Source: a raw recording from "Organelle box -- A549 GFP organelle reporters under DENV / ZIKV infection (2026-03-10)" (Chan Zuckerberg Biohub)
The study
Live human lung adenocarcinoma cells (A549), each well carrying one GFP-tagged organelle marker, were imaged in 3D every 6 hours on a spinning-disk confocal, either uninfected (two replicate wells) or after addition of Dengue or Zika virus. Each field pairs GFP with a label-free phase volume reconstructed from brightfield; machine-predicted nucleus and membrane channels exist but are not shown.

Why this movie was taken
It is one field of the uninfected control, well B3, in a set of 62 ACTB fields (31 uninfected, 16 Dengue, 15 Zika) collected for comparison across conditions. It was not chosen for what it shows and may be uneventful. Left: GFP-tagged ACTB, marking the actin cytoskeleton, as a maximum projection that may not span the whole cell depth (gamma 0.7, fixed contrast; brightest parts can saturate). Right: phase, one plane. 0.353 µm per pixel. Only 4 frames, at 0, 6, 12 and 18 h after the first, so cells can move, divide or detach unseen between frames. No correction for bleaching, drift or focus. Fields of one well may overlap and are not independent replicates.

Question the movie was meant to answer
Without virus, how do cell number, shape, position and the distribution and brightness of GFP-tagged actin compare across 18 h?

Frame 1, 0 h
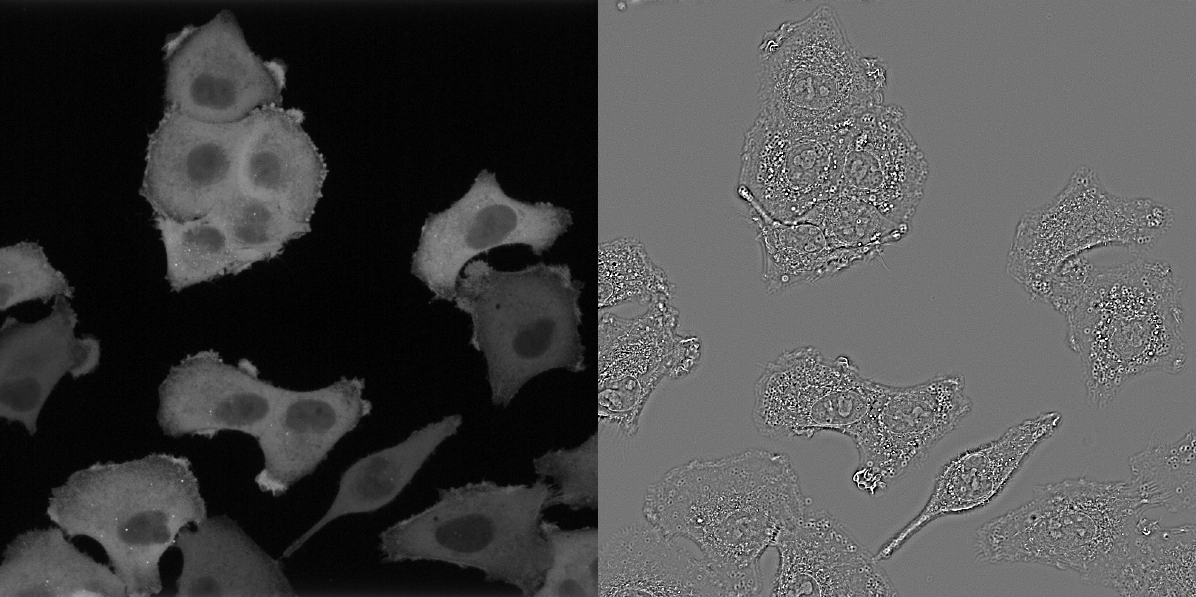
These A549 cells, lung adenocarcinoma cells of alveolar epithelial origin, carry GFP-tagged beta-actin, which cycles between soluble monomer and filaments. In migrating cells generally, Arp2/3-driven branching pushes out lamellipodia and ruffles, while myosin-loaded bundles contract the body and retract the rear. Without virus, this field asks how much actin, shape, position and number vary through ordinary crawling, contact and division over 18 h, the baseline for judging Dengue or Zika effects.

The culture is sparse, cells covering a little under 40% of the substrate, and most are well spread with room to move into. About five cells adhere in an island, others sit in pairs, and one is drawn into a spindle with a long thin tail. Its bright phase rim suggests it is thicker and less spread than its neighbours, so it may be a migrating cell with a slow-releasing rear or one still spreading; a single time point cannot tell. Actin-GFP fills the cytoplasm diffusely, suggesting a large monomer pool, and is lower in nuclei, consistent with the active export of actin by exportin-6 [PMC6694222]. It concentrates in ruffles and short spikes on free edges, where filaments are probably assembling or retraction fibres remain. Stress fibres are not evident, though tagged actin can enter bundles poorly and the projection may miss the basal layer. Small puncta may be actin patches on vesicles. Neighbours differ in brightness, probably through expression level and thickness. Phase shows granule-rich cytoplasm and intact nuclei with nucleoli; no cell is clearly rounded for mitosis or dying.

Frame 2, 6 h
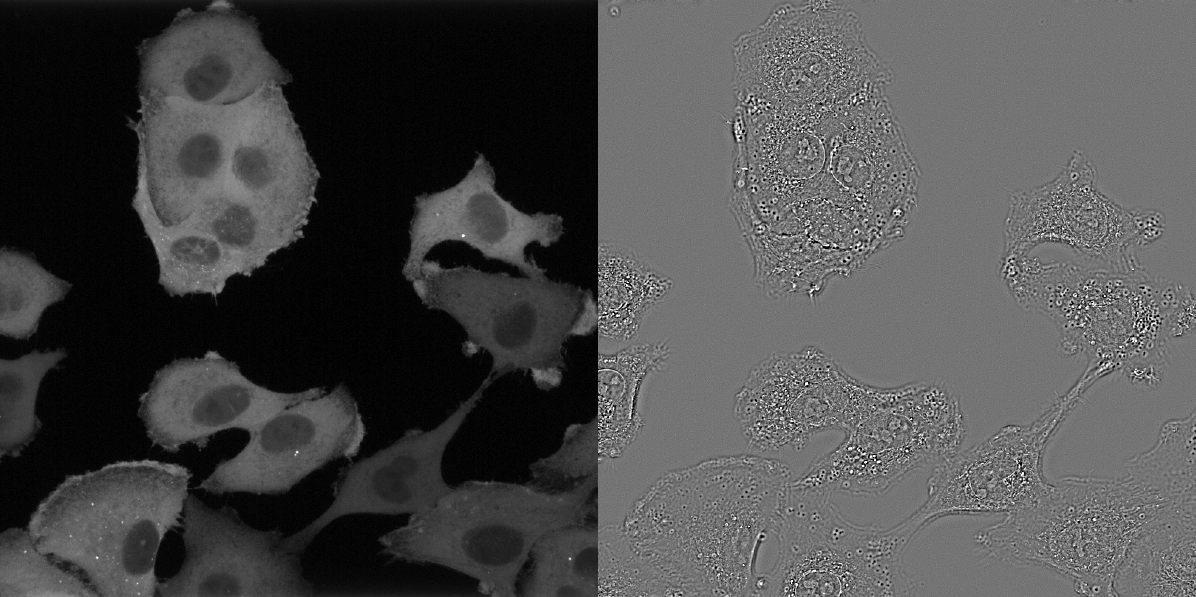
The cells are rebuilding their actin-driven edges and changing shape more than they travel. The former spindle cell spreads into a multipolar form, with one long process reaching the dimmer cell of the right-hand pair and its old tail still extended. Its nucleus lies only about 6 µm from where it was 6 h before, so it has anchored and spread rather than crawled away. Its actin-GFP is slightly fainter and its bright phase rim has gone, as expected if it has flattened.

In the central pair, a cleft now opens along part of the contact. The right-hand partner has lost the ruffle at its lower tip, which is now a tapered tail, and has an actin-rich arc on the opposite side, so it has probably repolarised. The large cell below fans out behind a broad actin-rich lamellipodium with its nucleus set back, while the left-edge pair draws apart.

The island keeps its five nuclei, suggesting stable adhesion, and enlarges by nearly a fifth as its margins spread. Its lower-left cell lengthens the arm it already laid along its neighbour's flank, from roughly 20 to 40 µm, still ending in a refractile knob in phase. No division or death is evident.

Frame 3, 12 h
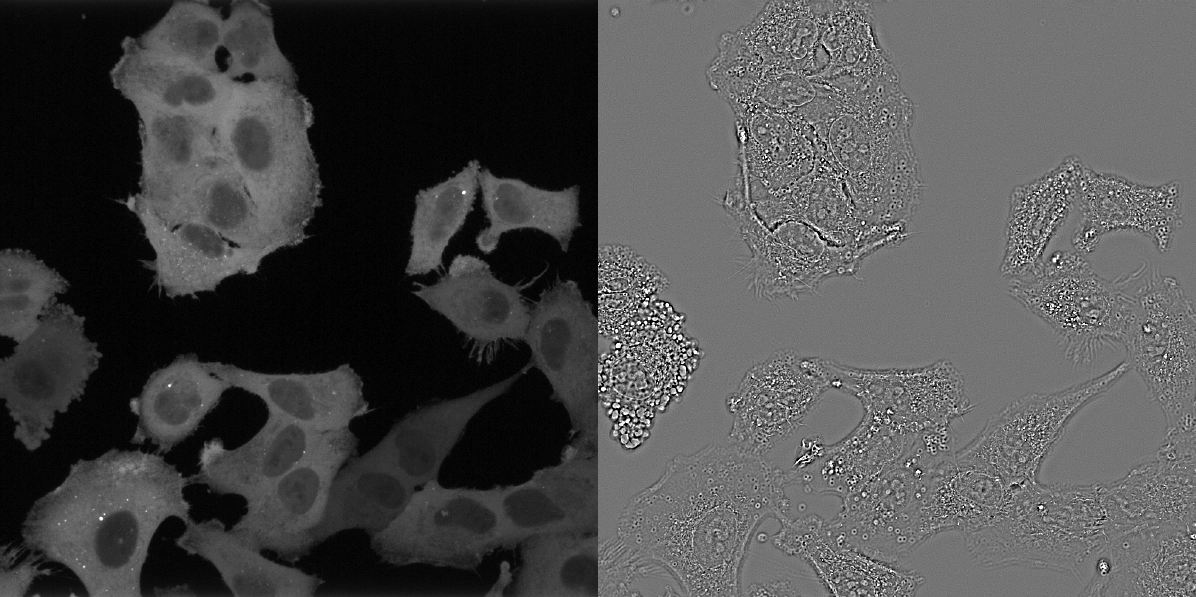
The culture has gone through a burst of proliferation: visible nuclei rise from about 17 to about 26 and have roughly doubled in several groups, although mitosis itself fell between frames. Where the upper cell of the right-hand pair lay, two smaller, equally bright cells now touch at one tip, most likely daughters. Its dimmer partner is also probably now two, though one could have crawled in from the edge. The central pair has gone from two nuclei to four, the island from five to about seven, and the broad cell at the lower right has two nuclei where it had one. The former spindle cell's lobed nucleus is replaced by two nuclei about 19 µm apart, which could belong to two daughters or to one binucleate cell.

Many actin-GFP spikes fringe one presumed daughter, probably retraction fibres left as its margin withdrew. The large fan-shaped cell stays single and has lost its smooth lamellipodial arc, so division is not universal.

The lower cell at the left edge is blebbing. Refractile bulges about 2 to 3 µm across crowd its margin in phase, and actin-GFP follows the same scalloped outline, so these are surface blebs rather than granules packed inside. In other cells, blebs swell where membrane parts from the actin cortex and retract within minutes once a new cortex forms inside them [PMC4632591]. Its nucleus keeps its outline and the cell stays attached, so death is not indicated; the trigger is unknown.

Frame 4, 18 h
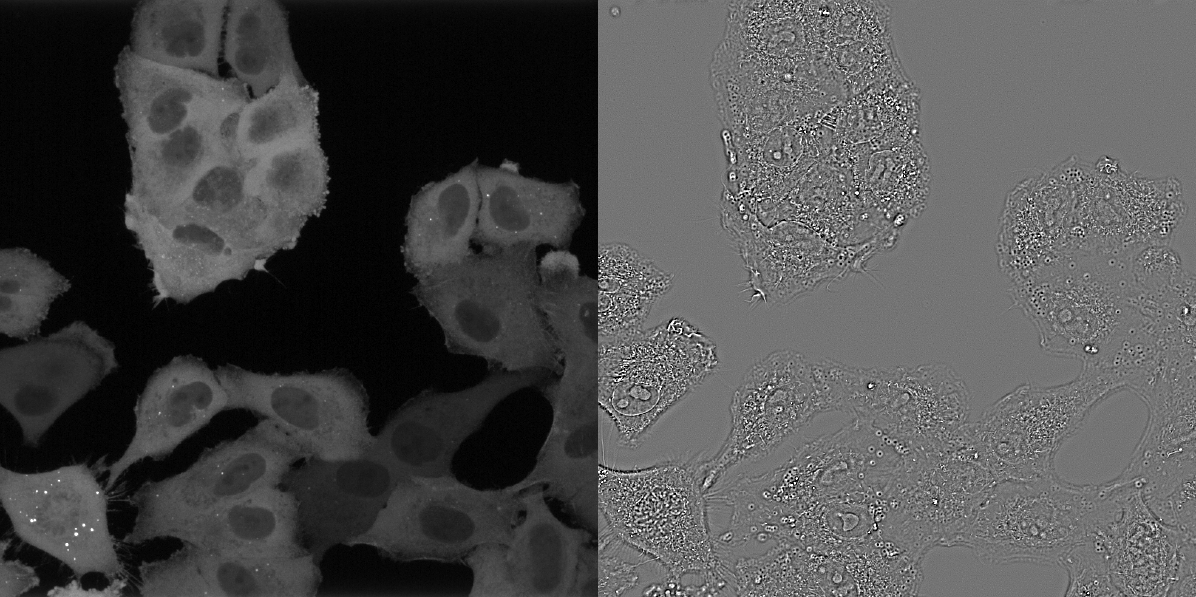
One cell is caught entering mitosis while others, already divided, spread and join. The large fan-shaped cell, single at 12 h, has drawn in its lamella, leaving fine actin-GFP strands that are probably retraction fibres. Its nuclear outline and nucleoli are gone; phase shows a tangle of short rods in their place, as condensed chromosomes would look. Actin-GFP has flooded the former nuclear region, rising from about a third of the cytoplasmic level to nearly equal, while interphase neighbours keep their nuclei at about 0.4 to 0.65. Together these fit prometaphase just after nuclear envelope breakdown, when the barrier between nucleus and cytoplasm is lost [PMC5778756]; the cell has begun to retract but has not rounded up. Its actin-GFP puncta are brighter and larger, perhaps aggregates or clustered endosomes.

The island now holds about nine nuclei. Two lie where one large nucleus sat on its right flank, in bright, probably thicker cytoplasm, suggesting recent daughters.

The presumed right-hand daughters have flattened against each other, and the spiky cell below has spread out, as expected if adhesion is re-forming after mitosis. One central cell has drawn out a tail. The former spindle cell's two nuclei are farther apart, in cytoplasm of different brightness, which favours two cells.

The blebbing cell at the left edge has lost its blebs and shows a smooth outline, a ruffled lamella and a clear nucleus with nucleoli. Its cortex has evidently resealed to the membrane, so the 12 h blebbing was reversible.

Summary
Uninfected A549 cells coupled actin-driven spreading and contact with division, filling open substrate while adherent groups largely stayed in place. Actin-GFP filled the cytoplasm, was lower in interphase nuclei and concentrated in edge ruffles and spikes. In migrating cells generally, branched assembly extends such edges and myosin contraction draws in others; neither was tested here.

From 0 to 6 h, cells mainly changed shape: the spindle cell became multipolar and the large lower-left cell formed a broad fan. By 12 h, several groups had gained nuclei, probably through divisions unseen between frames, and one left-edge cell was covered in blebs. At 18 h those blebs were gone, presumed right-hand daughters were flattened together and the island held about nine nuclei, up from five. The former spindle cell's two nuclei lay farther apart in cytoplasm of different brightness, favouring two cells over one binucleate cell. The fan-shaped cell was the one mitosis caught in progress: its nuclear outline was lost, rod-like condensed chromosomes were visible in phase and actin-GFP had entered the nuclear region, with retraction fibres at its margin. It was not yet rounded, which fits early prometaphase.

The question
The movie answers partly. Visible nuclei, counted by eye with edge cells uncertain, went from about 18 and 17 at 0 and 6 h to about 26 at 12 h and 28 at 18 h. Cell cover rose steadily from about 38% to 54% of the field. Groups kept their approximate positions, while shapes changed markedly and contact increased. Actin-GFP stayed mostly cytoplasmic with changing edge enrichment. Brightness differed persistently between cells. The island barely dimmed, by about 6%, whereas the right-hand bright lineage and the spindle lineage each fell by nearly half as they divided and spread, and the central group by roughly a quarter. A uniform loss such as bleaching does not explain that difference; flattening, dilution and expression are not separated. Four frames cannot give division timing or migration speed, and one field cannot establish the uninfected range or any viral effect.

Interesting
1. Actin-GFP puncta in the fan-shaped cell became brighter and larger rather than more numerous. Very bright ones rose from about four at 0 h to six at 12 h and thirteen at 18 h, when it was in apparent mitosis, while moderately bright ones stayed near 15 to 17 from 6 h. They could be aggregates, endosomal actin clustering at mitosis, or autofluorescent lysosomes. Confidence in the brightening is fairly high, assuming it is the same cell; identity is unknown. Phalloidin, LAMP1 and untagged controls would test this.

2. A left-edge cell blebbed at 12 h and had a smooth margin and clear nucleus at 18 h. Other uninfected fields also contain cells with bleb-like margins, so blebbing alone should not be read as viral damage. Confidence is high that it blebbed and recovered, low on the trigger, which could be cortical contraction or a brief osmotic or light stress. Imaging every few seconds with a membrane marker and myosin inhibition would distinguish these.

3. Several groups gained nuclei within the same 6 to 12 h interval. This could reflect partial cell-cycle synchrony after plating, or chance. Confidence is moderate to high for division, low for synchrony. FUCCI imaging every 10 minutes across wells plated at different times would test it.

